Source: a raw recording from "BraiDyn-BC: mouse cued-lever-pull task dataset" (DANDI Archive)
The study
The collection links wide-field calcium imaging of mouse dorsal cortex to behaviour while 25 mice learn, over 15 sessions, to pull a lever after a tone for water. Mice were also imaged at rest and, under anaesthesia, during sensory stimulation.

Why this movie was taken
It is one of many recordings, an awake resting session after training day 1, not chosen for its content. Head-fixed female VG1-GC#129 (VGluT1-Cre::Ai162, 153 days old), satiated; lever free, no tones or rewards. GCaMP6s in excitatory neurons reports population calcium through intact skull, not single cells. Left panel: blue-excited fluorescence, fixed contrast. Right panel: blue minus violet dF/F, reducing blood-flow signals (some remain on vessels), against each pixel's 25th percentile in the clip, -7.0% (black) to +29.6% (white); brighter = more active. Olfactory bulbs top, visual cortex bottom, left hemisphere left. 199 frames, 0-59.4 s, about 0.3 s apart, each averaging 9 raw frames, so faster events are blurred. Excerpt of a longer recording; spatial scale not recorded. Lever pulls: 18.7, 22.9-23.8, 24.1-25.0, 31.7-32.2, 47.3 s. Lick contacts: 0.0-0.7, 1.5-5.8, 7.0-9.9, 10.8, 11.8-12.4, 17.4-18.3, 32.0 s. A load sensor tracked body movement.

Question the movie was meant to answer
How is activity distributed across dorsal cortex over time in an uncued awake mouse, and does it relate to spontaneous movements, licks or lever pulls?

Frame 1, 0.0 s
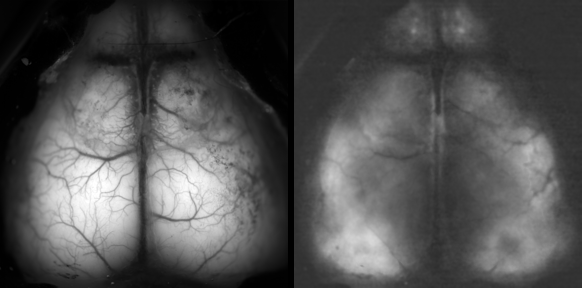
The dorsal cortex of this awake mouse works as linked maps: motor areas in front, body, mouth and whisker somatosensory areas behind and lateral to them, visual areas at the back, retrosplenial cortex along the midline, and the olfactory bulbs ahead. Glutamatergic neurons in these areas exchange long-range signals within and across hemispheres, while thalamic input and arousal set their excitability. Spiking opens calcium channels, and GCaMP6s reports the calcium summed over many cell bodies, dendrites and axons, outlasting the spikes by up to a second or so. With no tones or rewards, the session asks how much of this activity follows the animal's own movements.

The cortex is already engaged, and unevenly. Calcium is raised in both hemispheres in a lateral band over presumed somatosensory cortex and in posterior visual cortex, where the right side surrounds a dimmer core; midline retrosplenial and medial parietal cortex stay near baseline. Small active foci in both bulbs are probably glomeruli driven by sniffing. The mouse is licking, so orofacial feedback could feed the lateral band, but it does not readily explain the visual activity, which may reflect arousal or visual input. One frame cannot separate these, and dark branching lines are residual vessel signal.

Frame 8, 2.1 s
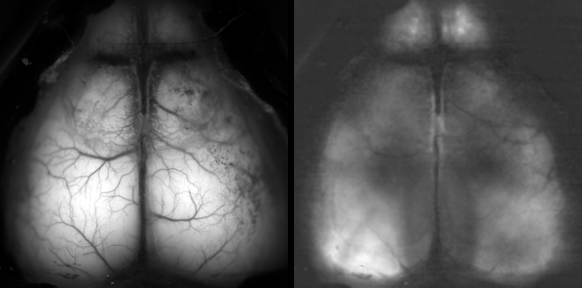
Activity shifts from the lateral somatosensory band toward the back of the cortex and the olfactory bulbs, so these regions are not following one shared drive. Presumed mouth and whisker cortex loses about a third of its calcium signal on both sides, mostly between 0.6 and 1.5 s. That window matches the lick pause from 0.7 to 1.5 s, smeared by GCaMP6s decay, and the fall stops once licking resumes. An orofacial contribution is therefore plausible, but the left band does not recover by 2.1 s and the right only slightly, so lick contacts alone probably do not set its level.

Right visual cortex dims by 1.2 s and stays low until 2.1 s, when calcium jumps within one frame across visual and adjoining posterior parietal cortex on both sides; left visual cortex, active throughout, reaches its peak then. Hemispheres differing this much suggest unequal input, perhaps from the two eyes, on top of a shared drive that produced the jump. At 2.1 s a patch of medial cortex, probably trunk or hindlimb somatosensory, stays low on both sides while its posterior neighbours rise, so the recovery is regional.

Both bulbs brighten by 0.9 s and stay raised, probably from stronger sniffing, though breathing was not measured.

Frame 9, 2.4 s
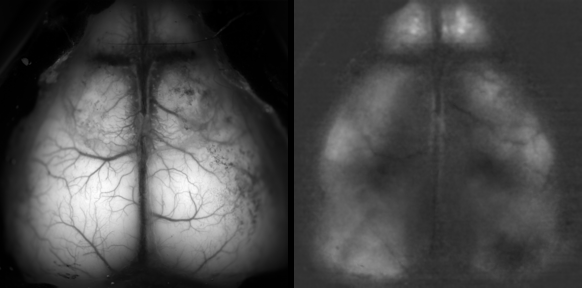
The cortex now swings the other way: posterior visual and medial areas lose calcium while a frontal-to-lateral strip gains a little on both sides. Left visual cortex, the most active cortical region at 2.1 s, falls sharply, and the right visual recovery proves brief, its core dimming again. Retrosplenial and medial parietal cortex sink too, so excitatory drive is probably dropping across the back and midline. Such a steep fall in 0.3 s is fast for GCaMP6s, so residual blood-flow signal may add to it.

Anterolateral frontal cortex, which in other mouse studies includes a face and mouth motor field (PMC10255067), brightens modestly, and presumed mouth and adjoining whisker somatosensory cortex gains only slightly while the rear of the lateral band fades. This bilateral pairing during continued licking fits an orofacial sensorimotor loop, although it comes about 0.9 s after licking resumed, so whisking or another facial movement is also possible. The bulbs stay active through the posterior fall, so their drive is at least partly separate.

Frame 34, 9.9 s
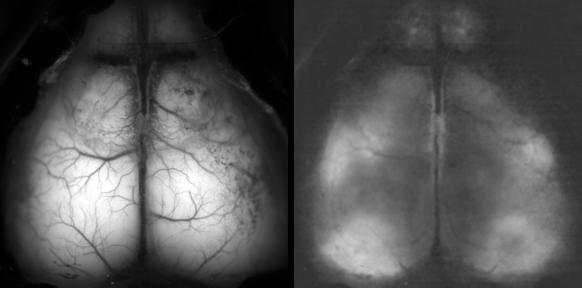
The cortex keeps alternating between a frontal-to-lateral network and the visual areas, but ends with both engaged. The anterolateral frontal and presumed mouth-whisker strip is strong on both sides from 2.7 to 3.6 s and weak by 4.8 s. At 5.4 s calcium jumps within one frame across visual and posterior parietal cortex of both hemispheres, then collapses by 6.0 s as the frontal-lateral strip takes over, repeating the back-to-front swing of 2.1-2.7 s. The strip is strong at 6.0-6.6 s, during a gap in licking (5.8-7.0 s), and weak at 7.5 s although licking has resumed, so lick contacts do not set its level. Body movement stays at two or more times the session average, so whisking, jaw or postural movement may contribute, as may internal fluctuations.

Visual cortex then recovers around a dim core on each side, probably higher visual areas flanking part of V1. At 8.4 s the left fills in strongly while the right core stays dim, which suggests unequal visual input. By 9.9 s both are broadly active, the right still dimmer centrally, so a shared drive may now add to it. Left activity also spreads medially into presumed forelimb somatosensory cortex, perhaps from paw movement, though no lever pull was recorded. The bulbs fade as cortex rises, consistent with weaker sniffing. Brightening beside the midline sinus is probably partly vascular.

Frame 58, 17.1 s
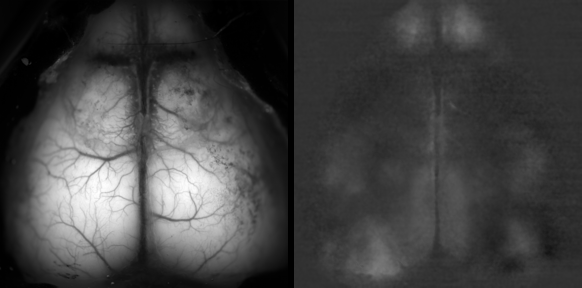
The cortex passes through two broad peaks of engagement into a quieter state. The first comes at 10.2 s, when calcium is raised across visual, somatosensory and parietal cortex of both hemispheres; presumed limb and trunk cortex stays high until 10.8 s while frontal cortex fades. A second peak near 12.3 s strengthens frontal and right somatosensory cortex and leaves left visual cortex brightest. Licks at 11.8-12.4 s accompany the second peak, but the first precedes the single contact at 10.8 s. Body movement averages 2.7 times the session mean at 10-12 s, so whole-body movement or arousal probably drives more of this than licking. The bulbs are strong at the second peak too, so the inverse relation with cortex suggested earlier does not hold.

By 13.5 s, after licking ends and as body movement wanes, frontal and lateral cortex have dropped sharply; dark vessel edges suggest blood-flow residue exaggerates this. Visual cortex fades more slowly to paired posterior patches, suggesting separate drive.

With no licks or pulls, retrosplenial cortex rises twice, briefly and on both sides: to about 5-6% at 15.6 s, back to baseline by 16.5 s, and again to 4-5% as a midline band at 17.1 s. Between the two, paired mouth-whisker patches appear. Its breadth beyond the sinus favours neural activity, perhaps a midline network that comes and goes at rest.

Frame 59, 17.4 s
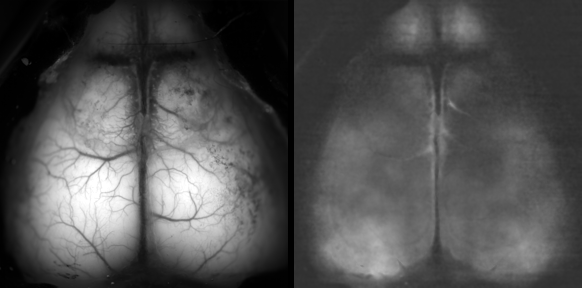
The cortex leaves its quiet state abruptly: within one frame, calcium rises across most of both hemispheres. The gain is largest in visual cortex, where the small left posterior patch spreads laterally, followed by the lateral band over presumed mouth and whisker somatosensory cortex. Frontal and medial sensorimotor areas rise less. Retrosplenial cortex gains too, from about 4 to 8%, but no longer stands out because the rest of the cortex catches up, so the midline-dominated pattern was brief.

Lick contacts resume at about 17.4 s, and body movement over 16-18 s averages well above the session mean, so the mouse is probably starting a bout of movement. Orofacial feedback could drive the lateral band, but a rise that also fills visual cortex suggests a broader arousal or whole-body movement signal, as reported in other awake mice. The bulbs, already active, brighten further, consistent with stronger sniffing. Midline vessel edges brighten at the same moment although the tissue does not shift sideways, so uncorrected blood-flow signal probably inflates part of this rise. The next lever pull is still 1.3 s away.

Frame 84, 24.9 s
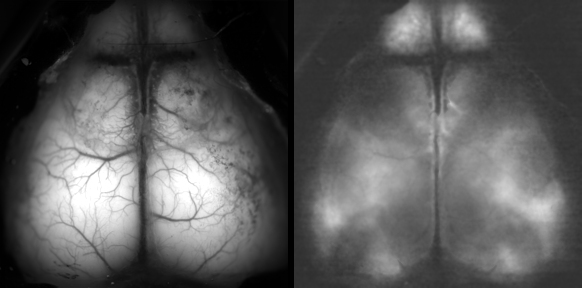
The cortex peaks, falls silent, then re-engages in a different pattern around the lever pulls. By 18.6 s, after building since 17.4 s, nearly all dorsal cortex and both bulbs are active. The rise began before the 18.7 s pull while the body was already moving, so lever feedback cannot have started it; general movement, arousal or movement preparation is likelier. By 19.8 s frontal and lateral cortex fall below baseline while visual and medial parietal cortex fade more slowly. Inhibition may contribute, but delayed blood-flow residue could exaggerate the dip. By 22.5 s cortex and bulbs are quiet, apart from weak posterior visual patches, and body movement has dropped to half the session average at 20-22 s.

During the 22.9-23.8 s pull, somatosensory cortex rises on both sides, probably including limb, trunk and whisker areas, while retrosplenial and much of visual cortex stay low. By 24.9 s, during the next pull, the activity strengthens, reaches medial frontal cortex and forms strong posterolateral foci, perhaps whisker or auditory cortex. Body movement runs at 2.5-2.8 times the session average here, so the bilateral breadth probably reflects whole-body movement rather than one forelimb alone. The bulbs return too, probably with sniffing. The two pull episodes therefore share engagement but not one cortical map.

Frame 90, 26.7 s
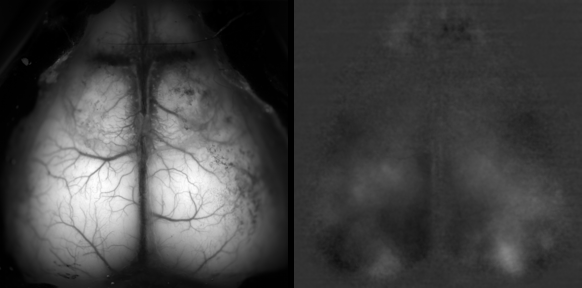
The cortex disengages as the second pull ends at 25.0 s and body movement falls from 2.8 to 0.2 times the session average, and its areas shut down in sequence. Bright vessel edges beside the frontal midline fade by 25.2 s, so uncorrected blood-flow or vertical movement signal inflated that strip, but paired medial frontal patches beside it fall more slowly, supporting real activity. Anterolateral frontal cortex slips just below baseline by 25.5-25.8 s, while the somatosensory-to-parietal band fades gradually on both sides over about 1.5 s. That slow fall fits waning movement feedback plus GCaMP6s decay.

The bulbs stay strong until 25.5 s, then collapse together by 25.8 s, probably as sniffing subsides.

Posterior visual patches outlast the rest: the right one holds nearly level at about 13-14% from 25.5 to 26.4 s as neighbouring cortex dims, while the left falls by almost half. Decaying calcium alone would not hold steady, so local visual drive probably continues, unequally between hemispheres, before the right patch also begins to fade at 26.7 s. Left retrosplenial and medial visual cortex end below baseline, perhaps through reduced excitation or delayed blood-flow residue.

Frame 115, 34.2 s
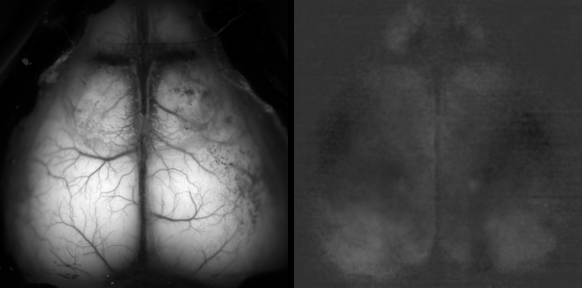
The cortex rests with visual areas waxing and waning on their own, then re-engages around the 31.7-32.2 s pull. Body movement is only 0.2 of the session average at 26-30 s. By 27.9 s the bulbs and left visual cortex are below baseline and the right visual patch has gone, so its drive was brief. Visual patches return on both sides by 29.1 s without a lick or pull, while the bulbs stay low, so the two do not share one drive. The bulbs recover by 30.6 s, before the pull, perhaps as sniffing or arousal builds.

Calcium begins to climb across frontal and parietal cortex at 31.5 s, with the V1 cores still low, and by 31.8 s nearly the whole cortex brightens. Vessel edges and tissue rims brighten too without a sideways shift of the tissue, so residual blood-flow or vertical movement signal probably inflates it. Presumed limb and trunk somatosensory cortex still outlasts the pull at 33.0 s, on both sides and broader on the right, while frontal and retrosplenial cortex are low. This fits lingering GCaMP6s signal or continued body movement, and the strong bulbs suggest sniffing. Visual cortex then rises broadly on both sides, peaking at 33.9 s and already fading at 34.2 s as lateral somatosensory cortex falls below baseline, again reversing the balance.

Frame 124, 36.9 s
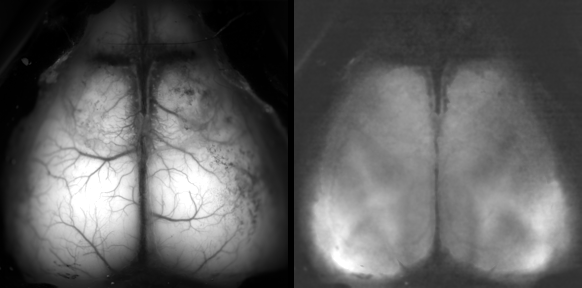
The cortex now fires two whole-cortex bursts separated by near silence, with no lick or pull recorded. First, presumed mouth, whisker and limb somatosensory cortex sinks below baseline on both sides at 34.8 s, while paired visual patches sharpen. By 35.1 s, calcium jumps across frontal, retrosplenial, parietal and visual cortex, relatively sparing paired cores in presumed limb cortex and V1. The burst fades by 36.0 s, leaving the right visual core well below baseline. Anterolateral frontal cortex rises alone at 36.3 s, lateral visual patches regrow, and at 36.9 s a stronger burst arrives, greatest in posterolateral visual cortex.

The bulbs stay low throughout, unlike at 18.6 s, so stronger sniffing probably does not accompany these bursts. The load sensor averages only 0.2 of the session mean around the first burst and 0.6 around the second, so gross body movement is an unlikely driver; facial movement or arousal cannot be excluded. Such synchrony after suppression resembles the slow, up-state-like waves of quiet or drowsy mice. Blood-flow residue may deepen the troughs, yet the spared cores favour neural activity. Earlier cortex-wide surges therefore need not reflect licking or pulling.

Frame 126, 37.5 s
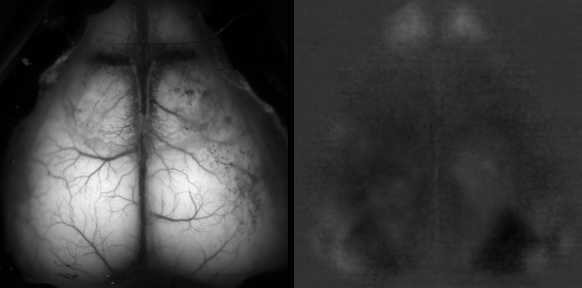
The second cortex-wide burst ends as abruptly as it began, while the olfactory bulbs switch on. Calcium drops in frontal, somatosensory, retrosplenial and visual areas together by 37.2 s, and most of the cortex is below baseline by 37.5 s. The blue-excited fluorescence dims too, so the fall does not come only from the correction. Such a shared stop suggests that common excitatory drive is withdrawn, perhaps with inhibition or a synchronous down-state, though 0.6 s is fast for GCaMP6s and delayed blood flow may deepen the trough.

The collapse keeps a regional map: presumed V1 cores, which joined the burst at roughly half the level of their lateral neighbours, sink lowest, especially on the right, while faint lateral visual patches and right medial parietal cortex decay less. V1 therefore probably receives a different balance of input from its neighbours.

Both bulbs brighten from 37.2 s as cortex falls, probably with renewed sniffing. This tempers the earlier separation of sniffing from these bursts: sniffing may follow the second one, perhaps as a brief arousal.

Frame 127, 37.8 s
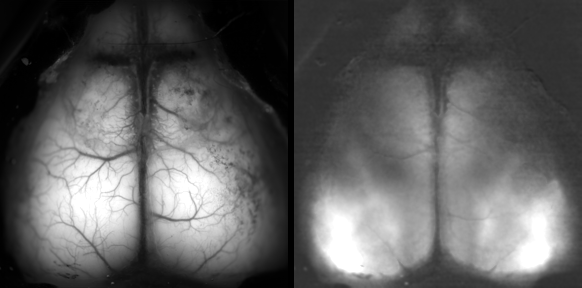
The cortex fires a third cortex-wide burst, about 0.9 s after the second, again with no lick or pull. Within one frame, calcium climbs from below baseline across visual, retrosplenial and medial frontal cortex of both hemispheres. The blue-excited fluorescence brightens too, and the sinus and large vessels stay dark, so most of the rise is probably neural. Recurrence after near silence strengthens the slow, up-state-like reading. Body movement is below the session average at 36-38 s, so gross movement is an unlikely cause, though facial movement or arousal remains possible.

Posterolateral visual cortex peaks on both sides, where faint patches survived the trough, so it may recruit early or receive the strongest drive. The right V1 core, deeply suppressed at 37.5 s, now joins but stays weaker than the strips beside it. Presumed limb and trunk cortex and anterolateral frontal and mouth areas lag, so the burst is not uniform.

The bulbs fade as cortex rises, weakening the suggestion that sniffing accompanies an arousal behind these bursts.

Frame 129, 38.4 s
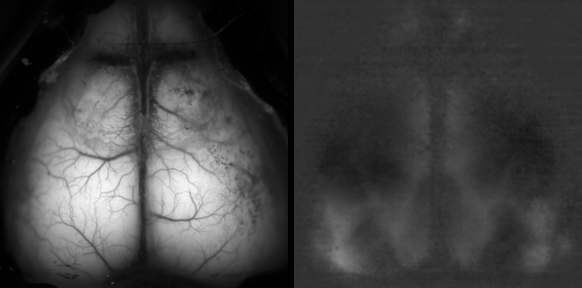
The third burst ends like the second: its shared excitatory drive seems to be withdrawn across both hemispheres, and most of the cortex nears or drops below baseline within 0.6 s. At 38.1 s medial frontal, retrosplenial and visual cortex still hold calcium while the V1 cores are already dimmer than the strips beside them. By 38.4 s retrosplenial cortex is near baseline, and weak activity remains in medial frontal cortex and in the strips on either side of V1, strongest in left posterolateral visual cortex. The same strips outlasting V1 after two bursts supports a stable regional circuit difference.

Presumed mouth, whisker and limb cortex sinks lowest on both sides, although it joined this burst weakly. Fatigue after strong firing therefore explains the trough poorly; reduced thalamic or cortical drive, or inhibition, fits better, with delayed blood-flow residue possibly deepening it. The blue-excited fluorescence dims too. The bulbs keep only faint foci, so sniffing probably does not surge as it may have after the second burst.

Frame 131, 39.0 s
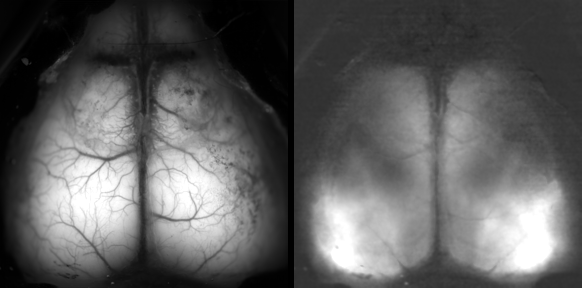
The cortex completes its silence and then fires a fourth burst, about 1.2 s after the third, again with no lick or pull. At 38.7 s excitatory activity is lowest in presumed mouth, whisker and limb cortex and in the V1 cores, the right most of all; retrosplenial cortex also dips, and the lateral visual strips have almost lost their calcium.

By 39.0 s calcium surges in both hemispheres through visual, retrosplenial and medial frontal cortex, far most strongly in posterolateral visual cortex. The V1 cores go from deep trough to strong activity, so their weaker part in earlier bursts was not fixed; rebound excitability or stronger shared drive could explain this. Presumed limb and trunk patches and anterolateral frontal and mouth areas again lag.

The blue-excited fluorescence brightens as well, while vessels stay dark, favouring neural activity. Recurrence at roughly 1-2 s intervals fits slow, up-state-like cycling, although drowsiness was not measured. The bulbs are at or below baseline, giving no sign of stronger sniffing.

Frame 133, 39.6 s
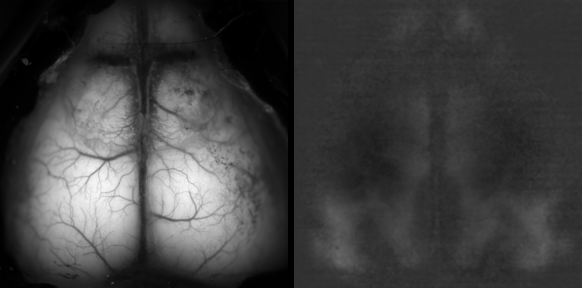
The fourth burst ends as shared excitatory drive appears to be withdrawn across both hemispheres. By 39.3 s every active area has lost calcium, but the burst's map persists, with posterolateral visual cortex highest and medial frontal cortex still raised. By 39.6 s most of the cortex is near baseline. The blue-excited fluorescence dims too, although delayed blood flow may still steepen the fall.

The V1 cores joined this burst strongly yet again empty before the visual strips on either side. Weak recruitment therefore cannot fully explain their early loss; quicker loss of input or stronger local inhibition could. Retrosplenial cortex also falls to about baseline, while paired medial patches just ahead of it stay faintly active. Presumed limb and mouth areas sink lowest despite joining weakly, again arguing against simple fatigue.

Both bulbs brighten faintly as the cortex quiets, more on the right, as after the second burst. Sniffing may thus follow some bursts, but inconsistently, since it was not evident after the third.

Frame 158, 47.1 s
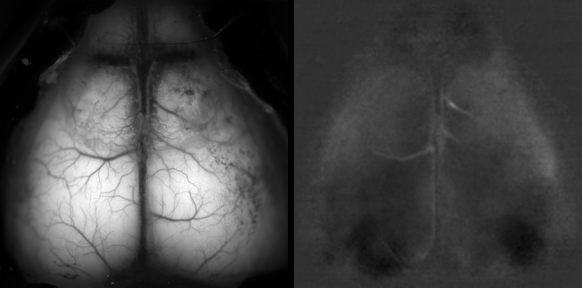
The cortex leaves the rapid run of bursts and cycles between deep troughs and briefer, more regional bursts while the body is almost still. From 39.9 s a bilateral trough deepens over somatosensory and visual cortex; retrosplenial cortex sinks with it, recovers first to form a midline band by 40.5 s, and dips again by 40.8 s. At 41.4-42.0 s the anterolateral frontal and mouth-whisker strips activate on both sides while the back stays suppressed. Without licking, and with body movement at 0.2 of the session average, internal fluctuations of a resting cortex are likely: in another mouse study these grew in anterolateral frontal cortex as arousal fell (PMC10592480). Whisking was not measured.

At 42.3 s another burst fills visual, retrosplenial and frontal cortex of both hemispheres, sparing presumed limb-trunk cores as before. Both visual cortices then fall far below baseline from 43.2 to 44.1 s. At 44.7 s visual, retrosplenial and medial frontal cortex fire again, with left visual cortex far stronger than right. By 45.9 s frontal, somatosensory and parietal cortex are raised while left visual cortex plunges, suggesting local loss of drive or inhibition.

At 47.1 s, just before the 47.3 s pull, only weak frontal and lateral activity remains, stronger on the right, and the bulbs are low. Unlike at 18.6 s, no cortex-wide surge immediately precedes this pull. Bright vessels are residual signal.

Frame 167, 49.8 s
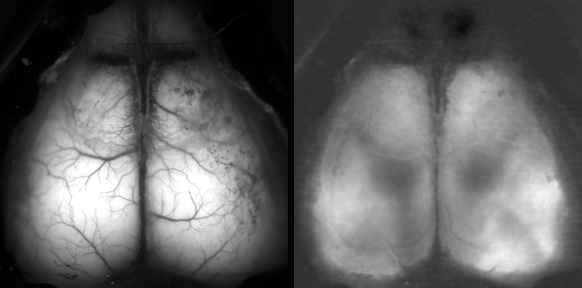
The cortex responds modestly around the 47.3 s pull, holds visual activity on one side for over a second, then fires another cortex-wide burst. At 47.4 s calcium rises weakly across somatosensory and frontal cortex on both sides, so engagement accompanies this pull without a large surge; bright vessels show that some of the rise is residual signal.

By 48.0 s both bulbs are strong, probably from sniffing, and right visual cortex holds several active patches that persist to 49.2 s. Left visual cortex responds weakly, then drops below baseline, so unequal visual input is likelier than arousal alone.

By 49.8 s, with no lick or pull, calcium floods both hemispheres, including left visual cortex, and is strongest in right posterolateral cortex. The blue-excited fluorescence brightens too. Presumed limb-trunk cores are again relatively spared, as in the earlier bursts, but anterolateral frontal cortex now joins strongly. The bulbs fall below baseline, again giving no sign that stronger sniffing accompanies the burst.

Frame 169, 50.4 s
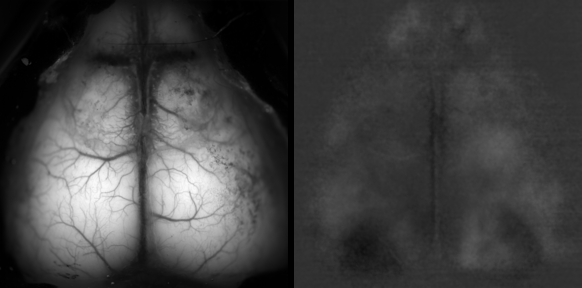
The burst ends as shared excitatory drive is probably withdrawn across both hemispheres. Calcium falls everywhere by 50.1 s with the burst's regional map still visible, and by 50.4 s most of the cortex is near baseline. The blue-excited fluorescence dims too, though delayed blood flow may steepen the drop.

Left V1 sinks furthest below baseline, while the lateral part of right V1 dips less and the strips on either side of it keep weak calcium. This again fits faster loss of input or stronger inhibition in V1 than in its neighbours, with the hemispheres still unequal.

Somatosensory cortex is only back near baseline at this point, so V1 empties ahead of it. A right-sided patch, probably forelimb cortex at the front edge of the spared limb-trunk core, keeps about 5% while its left counterpart is near baseline. No lever pull was recorded, so paw movement is only a guess.

Both bulbs rise from below baseline by 50.1 s, so weak sniffing may again follow a burst.

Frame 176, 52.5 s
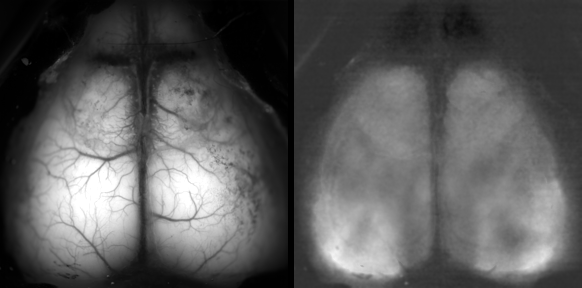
The cortex drops into a deep silence, makes a weak partial recovery, then fires another cortex-wide burst with no lick or pull and little body movement. By 50.7 s calcium is far below baseline across somatosensory, retrosplenial and left visual cortex, so somatosensory cortex joins the trough shortly after V1.

At 51.6 s excitatory activity returns modestly in visual cortex and in both anterolateral frontal strips. The visual part fails by 51.9 s, but the frontal strips persist and strengthen at 52.2 s while posterior cortex plunges, V1 cores lowest. Shared drive is therefore not uniformly withdrawn; local frontal circuits, or orofacial or whisker movement, may sustain the front. The same order, frontal strips over a suppressed back and then a burst, occurred at 42.0-42.3 s.

By 52.5 s both hemispheres surge within one frame, most strongly in posterolateral visual cortex, with the right V1 core still weaker. The blue-excited fluorescence brightens too, favouring neural activity. The bulbs stay below baseline, again giving no sign of stronger sniffing.

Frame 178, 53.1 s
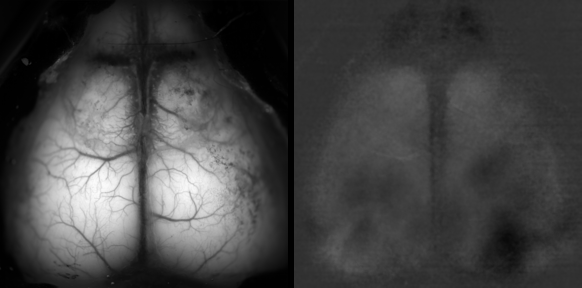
The fourth-burst pattern of ending repeats here: the cortex loses its shared excitatory drive in both hemispheres, but V1 on the right empties far ahead of the rest. By 52.8 s calcium has fallen everywhere, with the posterolateral visual strips still highest and the right V1 core already back to about baseline. By 53.1 s those strips have nearly lost their lead, and a right V1 trough has formed and widened. The blue-excited fluorescence dims too, though delayed blood flow may deepen the dip.

Left V1 dims relative to its neighbours but stays at or just above baseline, whereas it sank furthest after the 49.8 s burst. Early V1 loss is thus shared by both sides, but its depth switches hemisphere, which suggests changing visual input or local inhibition rather than a fixed defect.

Presumed limb-trunk cores return to about baseline on both sides, while frontal cortex, especially medially, keeps weak calcium, so the cortex does not yet fall silent. The bulbs stay below baseline, so no post-burst sniffing is evident so far.

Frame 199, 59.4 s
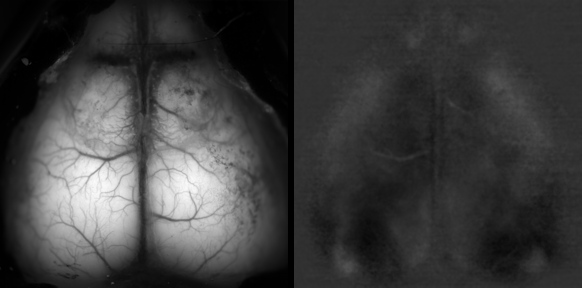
The cortex keeps cycling between bursts and troughs until the clip ends, with no lick or pull recorded and body movement only 0.2-0.3 of the session average. At 53.4 s visual cortex fires again, strongly across the left but only laterally on the right, where V1 keeps a dim core. At 54.0 s presumed mouth-whisker cortex is raised on both sides while medial frontal cortex falls below baseline. By 54.6 s both visual cortices are deeply suppressed, and at 54.9 s another burst fills them, posterolaterally strongest and including left V1, with medial frontal and retrosplenial cortex; a broader, weaker one follows at 56.1 s. Visual drive still differs between hemispheres, although unequal eye input is only one explanation: visual cortices also lose symmetry during rest in other mice (PMC10592480).

At 57.0-57.3 s both visual cortices sit far below baseline, yet retrosplenial cortex is back near baseline by 57.3 s, echoing its early recovery at 40.5 s. Its excitation is therefore partly separate, though blood-flow residue may deepen the trough.

At 57.9-58.2 s visual, retrosplenial and medial frontal cortex re-engage, relatively sparing limb-trunk and V1 cores. The bulbs keep small active foci this time, so quiet bulbs are not a fixed feature of that pattern. By 59.4 s weak anterolateral frontal-to-mouth strips and small posterolateral visual foci remain. Much spontaneous activity thus occurs in a nearly motionless mouse, though facial movement and arousal were not measured.

